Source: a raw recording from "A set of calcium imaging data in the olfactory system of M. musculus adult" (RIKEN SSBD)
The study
Two-photon GCaMP imaging in living adult mice of sensory neurons, their axon terminals in olfactory bulb glomeruli, and mitral/tufted cells, comparing activity during nasal airflow and during odors at several dilutions.

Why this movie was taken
It is one of many recordings in an odor and dilution series, not chosen for what it shows, and may be uneventful. A tracheotomized mouse, artificially sniffed (one cycle per 0.6 s, inferred), is given octylamine 1:100 (inferred from the file label) for 12 s; stimulus times are unknown, so exposure may or may not fall within the excerpt. GCaMP3 reports calcium in mitral/tufted cells (dendrites in glomeruli, inferred). Both panels show the same 326 x 24 µm strip, 0.66 µm per pixel. Top, gray: fluorescence, fixed contrast, lightly smoothed. Bottom: dF/F against the mean of 21-26 s, blurred 4 µm: black no change, red +30%, yellow +80%, white +150% or more, blue -25%, cyan -50%. There are 424 frames (about 410 distinct), 0.094 s apart, each the mean of 3 scans, covering 21.0-60.9 s of a 61 s recording. Motion and bleaching are uncorrected; detector offset is not subtracted. No structures are labelled.

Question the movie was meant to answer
Does mitral/tufted fluorescence change during the recording, and if so where, when and in which direction?

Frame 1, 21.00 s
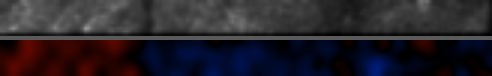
The strip probably crosses the glomerular layer of the olfactory bulb, where mitral and tufted cells spread their apical dendrites into tufts. In mice generally, sensory neurons expressing one odorant receptor converge on a few glomeruli and release glutamate there. The tufts depolarize and calcium enters, while periglomerular and other interneurons can suppress them. GCaMP3 reports that calcium, smoothed over hundreds of milliseconds. Because the tracheotomy separates breathing from nasal airflow, artificial sniffs set when octylamine reaches the epithelium; airflow alone can also drive some receptor neurons. The experiment asks which tufts are excited, suppressed or left alone.

The labelled neuropil is already moderately bright and falls into two or three territories, probably neighbouring glomeruli, separated by a narrow dark gap and a broader dim zone. Fine bright streaks in the end territory beyond the narrow gap may be dendrites. That territory sits modestly above its own 21-26 s mean, while the central one is slightly below its mean, and the difference changes at the gap. Separate activity in each glomerulus could produce this, perhaps with sniff-linked fluctuation, but one frame cannot exclude drift or noise. Because the reference includes this moment, it is not a proven resting level, and no strong odor response is evident yet.

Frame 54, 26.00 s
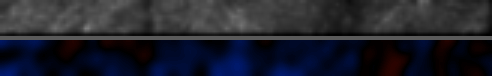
The mitral and tufted cell tufts show no sustained odor response over these five seconds; their calcium wavers weakly around a steady level. Averaged over a territory, the swings stay within about 8% of the mean, and they tend to change sign at the narrow gap. The end territory starts above its mean and is slightly below it by 22.7 s, just as the central one goes from below to above. The central tufts then stay slightly raised until about 25 s and are below their mean again at 26.0 s.

The tufts past the dim zone add a small ripple of a few percent at about 1.65 cycles per second, the inferred sniff rate. Airflow over the nose is known to pace receptor neurons and bulb output cells even without odor (PMC7378796), so weak airflow drive is plausible there. The tissue also shifts very slightly near this rhythm, so movement may contribute. The slower reversal at the gap means the contrast at 21.0 s was not a standing difference, and bleaching would not make the central signal rise and fall. This interval is also the reference, so any tonic drive is hidden in it.

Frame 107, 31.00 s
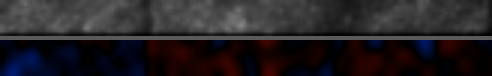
The mitral and tufted cell tufts still show no sustained odor response; their calcium, averaged over each territory, keeps wavering within about 10% of the reference mean. The central tufts recover from the dip at 26.0 s to near their mean by 26.85 s. The end territory beyond the narrow gap rises briefly by about 5% at 27.7 s, mostly near a bright streak, and is back near its mean by 28.55 s. At 29.3 s the tufts on both sides of the gap are raised together, while those past the dim zone stay near their mean. By 31.0 s the end territory is slightly below its mean, but the central one remains weakly raised.

The tufts past the dim zone, and more weakly the central ones, ripple by a few percent at the inferred sniff rate, while the end territory shows no clear ripple. Airflow may therefore drive some glomeruli more than others, although sniff-paced movement could also contribute. The joint rise at 29.3 s could be shared input or a small focus shift. The central elevation is no larger than earlier swings, so it is not evidence that octylamine has arrived.

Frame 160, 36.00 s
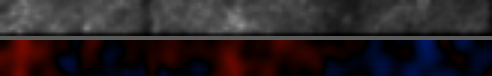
The mitral and tufted cell tufts still show no clear odor response: averaged over each territory, their calcium rises and falls within roughly 10% of the reference mean. The end territory rises by about 5% at 31.85 s, most strongly at its small bright spot, but by 32.7 s it and the central tufts are both slightly low. Its outer part rises again to about 10% between 35.7 and 36.0 s. The central tufts are weakly raised from 33.45 s to 36.0 s, while the tufts past the dim zone rise at 35.15 s and are below their mean by 36.0 s. The tufts past the dim zone again ripple at the inferred sniff rate, so reversals within a second there fit one airflow cycle better than a sustained odor drive.

Some local contrasts persist instead. The bright central patch usually gains signal on one flank and loses it on the other, and a small spot beside a streak past the dim zone stays low. Paired gain and loss fits a slow sideways drift of the tissue, a few tenths of a micrometre since the reference, so part of the central elevation may be displacement rather than calcium.

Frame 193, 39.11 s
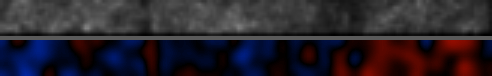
The mitral and tufted cell tufts change their balance across territories at 39.11 s, but no sustained odor response is established. The central tufts are raised by about 8% at 36.47 and 37.04 s while the end territory stays near its mean. The central rise has mostly faded by 37.60 s, too short-lived to be a response outlasting many sniffs. The territory past the dim zone is about 5% above its mean at 37.60 and 38.07 s and back at it by 38.54 s. At 39.11 s it averages about 8% up, with small spots higher, as the outer end territory falls about 8% and the central tufts slip just below their mean.

In three other octylamine trials at this site, the first half second of the odor response begins much like this, with a 4-8% gain past the dim zone and a 4-8% loss in the central tufts. Octylamine could therefore have just arrived. However, 39.11 s is a single image, grainier than its neighbours, and its changes barely exceed earlier swings; the bright central patch also fades, so a focus shift remains plausible. Only persistence would favour an odor response.

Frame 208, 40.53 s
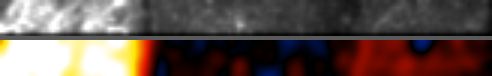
The mitral and tufted cell tufts of the end territory are now strongly excited, the first clear response in the recording. Their GCaMP3 signal averages 140% or more above the reference, the top of the display scale, and bright oblique streaks, probably dendrites, stand out from dimmer tissue between them. The rise itself is not seen: the image from 39.11 s is simply held until 40.43 s, so its onset and speed are unknown, and the clock may not count all the time that passed. A focus shift cannot explain the change, because the central tufts stay near their mean and the excitation ends sharply at the narrow gap. That boundary supports the gap as a border between glomeruli. Octylamine has probably reached receptor neurons feeding this glomerulus, whose glutamate release depolarizes the tufts. In three other octylamine trials at this site the same territory climbs to this level in about half a second.

The territory past the dim zone is about 11% raised, which could be weaker drive or another fluctuation. The central tufts show no clear suppression in this single image. Whether the strong response outlasts several sniffs is still open.

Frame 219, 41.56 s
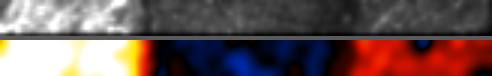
The end-territory tufts hold their strong excitation through nearly two sniff cycles, but the part next to the narrow gap already pulses with them. The outer tufts stay at the top of the display scale, while the inner ones peak near 41.0 s, ease to about 135% above the reference at 41.2 s and return to about 145% by 41.56 s, one inferred sniff cycle after the first peak. Because the display saturates, the real ripple is probably larger than it looks. A renewed rise needs fresh calcium entry, so this favours repeated glutamate input over one large burst still decaying.

The tufts past the dim zone dip to about 6% at 40.71 s, recover to 15% by 41.00 s and average about 22% by 41.56 s, strongest around an oblique streak that is probably a dendrite. This is several times earlier swings, so weaker octylamine drive to a second glomerulus is likely.

The central tufts drift 3-5% below their mean. Interneuron suppression could contribute, but the deepest loss sits where the small bright patch fades, so a focus shift may explain some of it.

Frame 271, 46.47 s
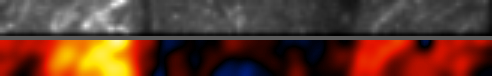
The end-territory tufts pulse with the sniff while losing excitation unevenly, so this territory is not one uniform unit. Next to the narrow gap, the inner tufts peak every 0.6 s or so, each swing spanning about 10-25%, as they sink from about 145% to around 110% above the reference by 42.41 s and then more slowly to about 80% at 46.47 s. The outer tufts stay higher at first but drop to 43% by 45.62 s and 17% at 46.47 s. Their peaks come about 0.2 s before the inner ones, and the same lead appears in three other trials at this site. Tissue movement would shift both parts at once, so these are probably sniff-paced glutamate bursts. Two glomeruli could explain the split; so could mitral and tufted cells of one glomerulus, which are known to peak at different points of the sniff (PMC7378796). Adaptation, local inhibition or falling odor level may silence the outer tufts first.

The tufts past the dim zone average about 30-35% raised from 43 to 45.8 s, then ease to 22%. That is far beyond earlier swings and supports weaker odor drive. The central tufts average 4% below their mean almost everywhere until 45.7 s, then return to it. In the other trials they also fall as the odor response begins, so weak suppression is probable, although focus shift or movement may add to it.

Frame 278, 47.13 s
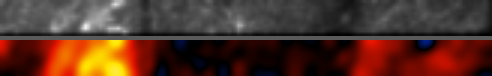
The end-territory tufts next to the narrow gap stay excited and pass through another sniff cycle while the outer tufts lose nearly all of their remaining calcium signal. The inner tufts dip from about 80% to 52% above the reference at 46.75 s, then regain about 72% by 47.03 s, 0.6 s after their previous peak. A fresh rise this late cannot be GCaMP3 decay alone, so a new burst of glutamate input with the next sniff is likely. The central tufts sink and recover at almost the same times but by only a few percent, so a focus shift could contribute little of it.

The outer tufts do not share that recovery: most are within about 10% of the reference by 47.13 s, apart from one corner. This strengthens the case for separately driven or inhibited groups. The tufts past the dim zone slip from 22% to about 15%, roughly half their earlier level, so their weaker response is waning. The central tufts are back near their mean.

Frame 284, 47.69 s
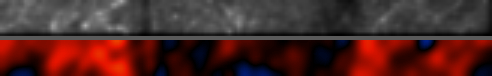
The inner tufts of the end territory, beside the narrow gap, now lose more than half of their remaining excitation. Their GCaMP3 signal falls from about 68-72% above the reference to 35% by 47.41 s, then eases only to 26% by 47.69 s. A drop over a few hundred milliseconds fits calcium clearance and GCaMP3 decay, whose half-time is roughly 0.13 s at body temperature in solution (PMC4630588), after glutamate input stops or weakens sharply. Where the next sniff peak should fall, near 47.6 s, there is only a shoulder, so this sniff adds little calcium; weak residual input could explain it.

The tufts past the dim zone have fallen to about 14%, less than half of what they held until 45.8 s, and the outer tufts lie within about 10% of their mean. All responding territories are thus weakening together, which favours a common cause such as falling odor drive over adaptation confined to the end territory. The central tufts rise slightly above their mean, by about 5%, with a small paired gain and loss around the bright patch that suggests slight displacement.

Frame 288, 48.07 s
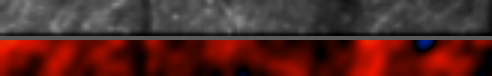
The inner tufts of the end territory have now lost most of their excitation, falling from about 26% above the reference to roughly 14% by 48.07 s. Most of this drop comes by 47.88 s. With no clear rebound over more than one sniff cycle since 47.03 s, effective glutamate drive has become weak for the moment, leaving calcium clearance and GCaMP3 decay. In three other octylamine trials at this site the tufts reach a similar low 12-13 s after their response begins, about when a 12 s exposure should end, so odor offset is a good candidate. The onset was not recorded here, so this timing cannot be checked directly.

The outer tufts do not follow this decline: they rise from 8% to about 17%, most at their far corner. The central tufts also rise, from about 4% to 11-13% above the mean by 47.88 s, and stay raised. Release from lateral inhibition could explain this opposition, but the bright central patch and a nearby spot sharpen too, so a focus shift is equally plausible. The tufts past the dim zone remain weakly raised, at about 13-16%.

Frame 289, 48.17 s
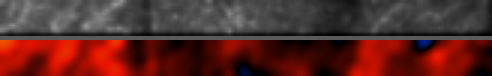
The end-territory tufts abruptly regain calcium signal on both sides of their earlier split. The inner tufts next to the narrow gap go from about 14% to 25% above the reference in one 0.094 s step, and the outer tufts rise from about 17% to 22%, more at the far corner. GCaMP3 can begin to rise this quickly, so a new burst of glutamate release is plausible, and a shared burst would mean the inner and outer groups can still be driven together. The step starts about two sniff cycles after the 47.03 s peak, as expected if a sniff paces it.

The central tufts lose a little of their recent small elevation at the same moment, while those past the dim zone stay about 16% raised. Lateral inhibition could produce this opposition, but the end territory's oblique streaks also sharpen, so a brief focus shift remains possible. One frame cannot decide between them.

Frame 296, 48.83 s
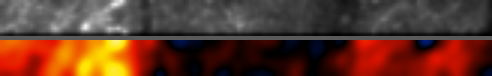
The end-territory tufts are strongly re-excited, led by the inner tufts beside the narrow gap. Their GCaMP3 signal holds near 26-31% above the reference until 48.64 s, then jumps in two frames to about 71% as the bright spots and oblique dendrite-like streaks intensify. This size makes a focus shift an unlikely main cause.

The two jumps, just before 48.17 s and after 48.64 s, lie about one sniff cycle apart and continue the rhythm seen before the low, so successive sniffs are probably delivering glutamate bursts again. In three other octylamine trials at this site the same regrowth follows the same low, 12-13 s after response onset. A fluctuation in odor delivery would not recur so regularly. Because a 12 s exposure should be ending about then, a post-odor response is the leading reading: clearing odor may relieve inhibition or an overdriven input, though neither is measured here.

The outer tufts rise less, to about 32%, preserving the split. The central tufts slip to around their mean, while those past the dim zone average about 19% raised.

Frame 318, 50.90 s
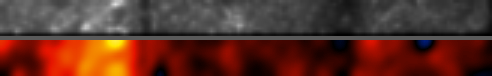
The inner tufts beside the narrow gap stay strongly excited for two more seconds and pulse once per sniff. Their GCaMP3 signal peaks at about 74% above the reference at 48.92 s, 97% at 49.49 s, 99% at 50.05 s and 86% at 50.62 s, with troughs of 59-72% between, and is down to 56% at 50.90 s. The peaks lie about 0.57 s apart. Each rise needs new calcium entry, so sniff-linked glutamate bursts probably continue.

The outer tufts pulse at almost the same moments, peaking at 30-34% before sinking to about 15% by 50.90 s. Their earlier lead of about 0.2 s over the inner tufts has gone, so the two groups now appear to share the timing of their drive but not its strength.

The tufts past the dim zone ripple weakly with them and slip from about 20% to 12%. The central tufts lie 3-12% above their mean and tend to dip when the inner tufts peak. Their swings are far smaller, so sniff-paced movement could account for the central ripple but hardly for the inner one.

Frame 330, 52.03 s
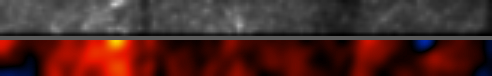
The inner tufts of the end territory lose excitation again while keeping their sniff rhythm. Their GCaMP3 signal rises from about 50% to 69% above the reference by 51.28 s, falls to 47% at 51.56-51.66 s, recovers slightly to 51% by 51.84 s, then drops to about 33% at 52.03 s. The outer tufts share the first rise, then sink to about 5%.

The two peaks lie 0.57 s apart and continue the earlier train, so sniff-driven glutamate bursts are probably riding on a waning response. The central tufts dip at both peaks and their bright patch fades, so movement or lateral inhibition may also follow the sniff, but by only a few percent.

The strong response has now died away twice, and three other trials at this site show the same second decline. If octylamine had already been turned off at the earlier low, this is its after-response fading; clearance of leftover odor, adaptation and inhibition all remain possible. The tufts past the dim zone rise slightly at both peaks but average only 8-19% above reference, so their response is weaker than before 50 s.

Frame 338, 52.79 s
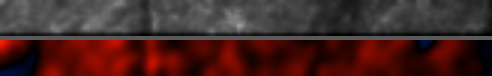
The inner tufts of the end territory lose most of their remaining excitation, after one more small rise. Their GCaMP3 signal, about 33% above the reference at 52.03 s, dips to 26%, peaks at 38% at 52.41 s as the oblique dendrite-like streaks brighten, then falls to roughly 17% by 52.79 s. This peak again comes about one sniff cycle after the last, so rhythmic, sniff-linked drive continues on a waning response.

The fall takes about 0.4 s, within reach of calcium clearance and GCaMP3 decay. Movement with each sniff still contributes: the central tufts dip slightly around the peak, and as the streaks blur the central edge of the narrow gap gains signal, which fits a small shift of the tissue.

The tufts past the dim zone stay weakly raised, around 8-12%. Fading of both responses together fits drive being withdrawn, but an earlier decline reversed, so persistence must decide.

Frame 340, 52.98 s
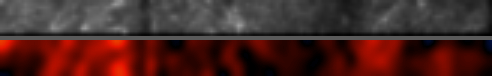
The inner tufts of the end territory regain a little calcium signal, going from about 17% above the reference to roughly 21% by 52.98 s. The rise comes about 0.57 s after the 52.41 s peak, so the sniff-paced train is still running as the response wanes. This suggests that some glutamate drive persists. The outer tufts take part, their small patches below the mean mostly disappearing.

Movement paced by the sniff is a serious rival for a rise this small. The oblique dendrite-like streaks and bright spots sharpen together, while the gain along the narrow gap's central edge fades and the central tufts slip closer to their mean. This reversal suggests that displacement exaggerated the fall at 52.79 s.

Past the dim zone, the tufts around the oblique streak rise to about 18%, but the others change little, so broad renewed excitation there is not established.

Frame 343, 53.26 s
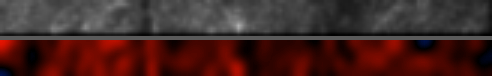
The inner tufts of the end territory complete another small calcium rise and lose it again. Their GCaMP3 signal peaks at 53.07 s, about 24% above the reference, then falls to roughly 15% by 53.26 s. This peak follows the one at 52.41 s by about the inferred 0.6 s sniff cycle and is smaller. Sniff-paced glutamate bursts, fading as octylamine clears or the tufts adapt, would fit.

A fall of this size in 0.2 s is compatible with GCaMP3 decay. However, the oblique streaks blur and the central tufts rise from their dip at the peak, so sniff-paced movement probably contributes now that the calcium change is only a few percent, and this peak alone cannot prove continuing drive.

The outer tufts stay within about 10% of their mean, with small patches below it. Those past the dim zone remain weakly raised, around 9%, as the gain around their streak fades.

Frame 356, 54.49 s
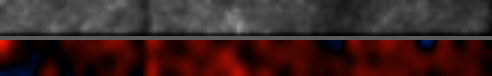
The inner tufts of the end territory fade close to their reference level through shrinking sniff-paced rises. Their GCaMP3 signal climbs from about 12% to 20% above the reference at 53.64 s, again about 0.6 s after the last peak, then falls to 11% by 54.11 s. The next beat, at 54.20 s, reaches only 14%, and by 54.49 s the signal is about 7%. Sniff-paced glutamate drive therefore seems to be ending, as expected when odor is cleared, although adaptation remains possible.

The central tufts dip at 53.64 s, as at earlier peaks, so movement still shares the rhythm. They dip again at 54.11 s as the inner tufts fall, so the opposition is not strict. Their rise to roughly 9% by 54.49 s is within earlier swings.

The outer tufts lie near their mean, except one persistent raised corner. Past the dim zone, the tufts stay about 6-12% raised, now no weaker than the inner ones; lingering drive or slow drift could explain this.

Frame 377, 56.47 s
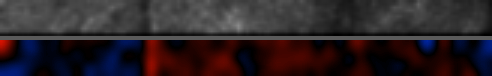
The inner tufts of the end territory have lost their remaining excitation, and by 56.47 s most of the territory lies slightly below its reference mean. At 54.77 s the inner and outer tufts are weakly raised together, by about 7%, one sniff cycle after the small 54.20 s peak. The central tufts and the gain along the narrow gap's edge fade at that moment, so sniff-paced movement could account for this. The signal is near the mean by 55.15 s and, from 55.52 s, the inner tufts settle about 3% below it with no recovery, as expected once glutamate drive stops.

The shallow undershoot could reflect lingering inhibition, but bleaching, displacement or airflow drive within the reference could also produce it.

The tufts past the dim zone average about 9% at 54.77 s, then waver down to near their mean, so their weaker response also seems to be ending. This favours a common loss of drive over adaptation confined to the end territory. The central tufts stay weakly raised, within earlier swings.

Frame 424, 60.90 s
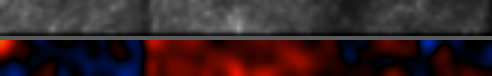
The end-territory tufts stay quiet for the last four seconds, the inner ones about 3% below the reference mean and the outer ones close to it, with no return of the strong response. The earlier decline near 48 s reversed within a second; this one persists over about seven sniff cycles. The inner tufts also no longer pulse, although the central tufts and those past the dim zone still ripple by a few percent at the sniff rate. Sniffing or its movement therefore continues, and the large inner pulses belonged to the response. The slight undershoot remains ambiguous, but uniform bleaching fits poorly because the central tufts do not fall too.

The tufts past the dim zone waver around their mean, slightly low at 58.73 s and 5% up at 60.15 s. The central tufts range from about 4% to 12%, highest at 58.73 and 60.90 s as their bright spot sharpens. The tissue has drifted by more than a micrometre since the reference, so displacement may explain much of this.

Overall, octylamine probably excited the end territory strongly and the one past the dim zone weakly. The central tufts were probably suppressed by a few percent during the strong response. The second excitation near 49 s recurs in other trials and may be a post-odor response.

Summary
In mice generally, olfactory sensory neurons release glutamate onto mitral and tufted cell tufts in glomeruli, while local interneurons limit that drive. Here GCaMP3 reports the tufts' calcium. From 21 to 39 s territory averages only wavered, within about 10% of the reference mean, with a small sniff-rate ripple clearest past the dim zone. The image at 39.11 s is then held until 40.43 s, so the onset was not recorded. At 40.53 s the end territory beyond the narrow gap was already about 140% or more above reference, stopping at the gap, probably a border between glomeruli. It then pulsed about every 0.6 s. Its outer tufts faded to 17% by 46.47 s; the inner tufts fell to about 14% at 48.07 s, returned to 71% by 48.83 s and 97-99% at 49.49 and 50.05 s, then waned. From 55.5 s the end territory stayed near or slightly below its mean. The tufts past the dim zone averaged 30-35% at 43-45.8 s, about 15-20% to 50 s, and returned to baseline by about 56 s. The central tufts sat about 4% low until 45.7 s. Stimulus times are unknown, and the held image may hide more time than the clock counts.

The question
Yes: mitral/tufted fluorescence changes, mainly upward. Where and in which direction are clear for the end territory; when it began is not, beyond 39.11 to 40.53 s. That territory is strongly excited at 40.53 s, low at 48.07 s, high again at 48.83 s, nearly back by 54.49 s and slightly below its mean at 60.90 s. Past the dim zone a weaker increase is well supported, being several times earlier swings and repeated in three other trials at this site. The central tufts show a small decrease during the strong response. It is of the same order as earlier brief swings, but sustained and repeated at odor onset in those trials, so weak suppression is probable; movement or focus may contribute. Attribution to octylamine is inferred from the response and its repetition.

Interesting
1. The inner tufts outlast the outer ones, and until about 47 s the outer tufts peak roughly 0.2 s earlier in each sniff cycle; the same lead appears in three other trials. After the low both pulse together. This could reflect two glomeruli, or mitral and tufted cells of one glomerulus, which are known to differ in sniff phase (PMC7378796). I am sure of the split, not its cause. Labelling receptor-specific axons or filling single cells would test it.

2. Strong excitation returns within a second after the 48.07 s low. The other trials repeat this low and regrowth 12-13 s after response onset, about when a 12 s exposure should end, so a post-odor response is likelier than a chance change in delivery. The repetition is secure; the mechanism is a guess. Varying odor duration with an odor monitor, with receptor-axon imaging and local inhibitory blockade, would test it.

3. The inner tufts peak about every 0.6 s from 41.0 to 54.2 s, with a weak beat near 47.6 s, which suggests sniff-paced glutamate bursts. My confidence is fairly high for the large pulses: they far exceed the central ripple, differ in phase between inner and outer tufts, and vanish after the response. Movement may matter for the smallest ones. Changing the sniff rate while imaging a calcium-insensitive reference fluorophore would test this.

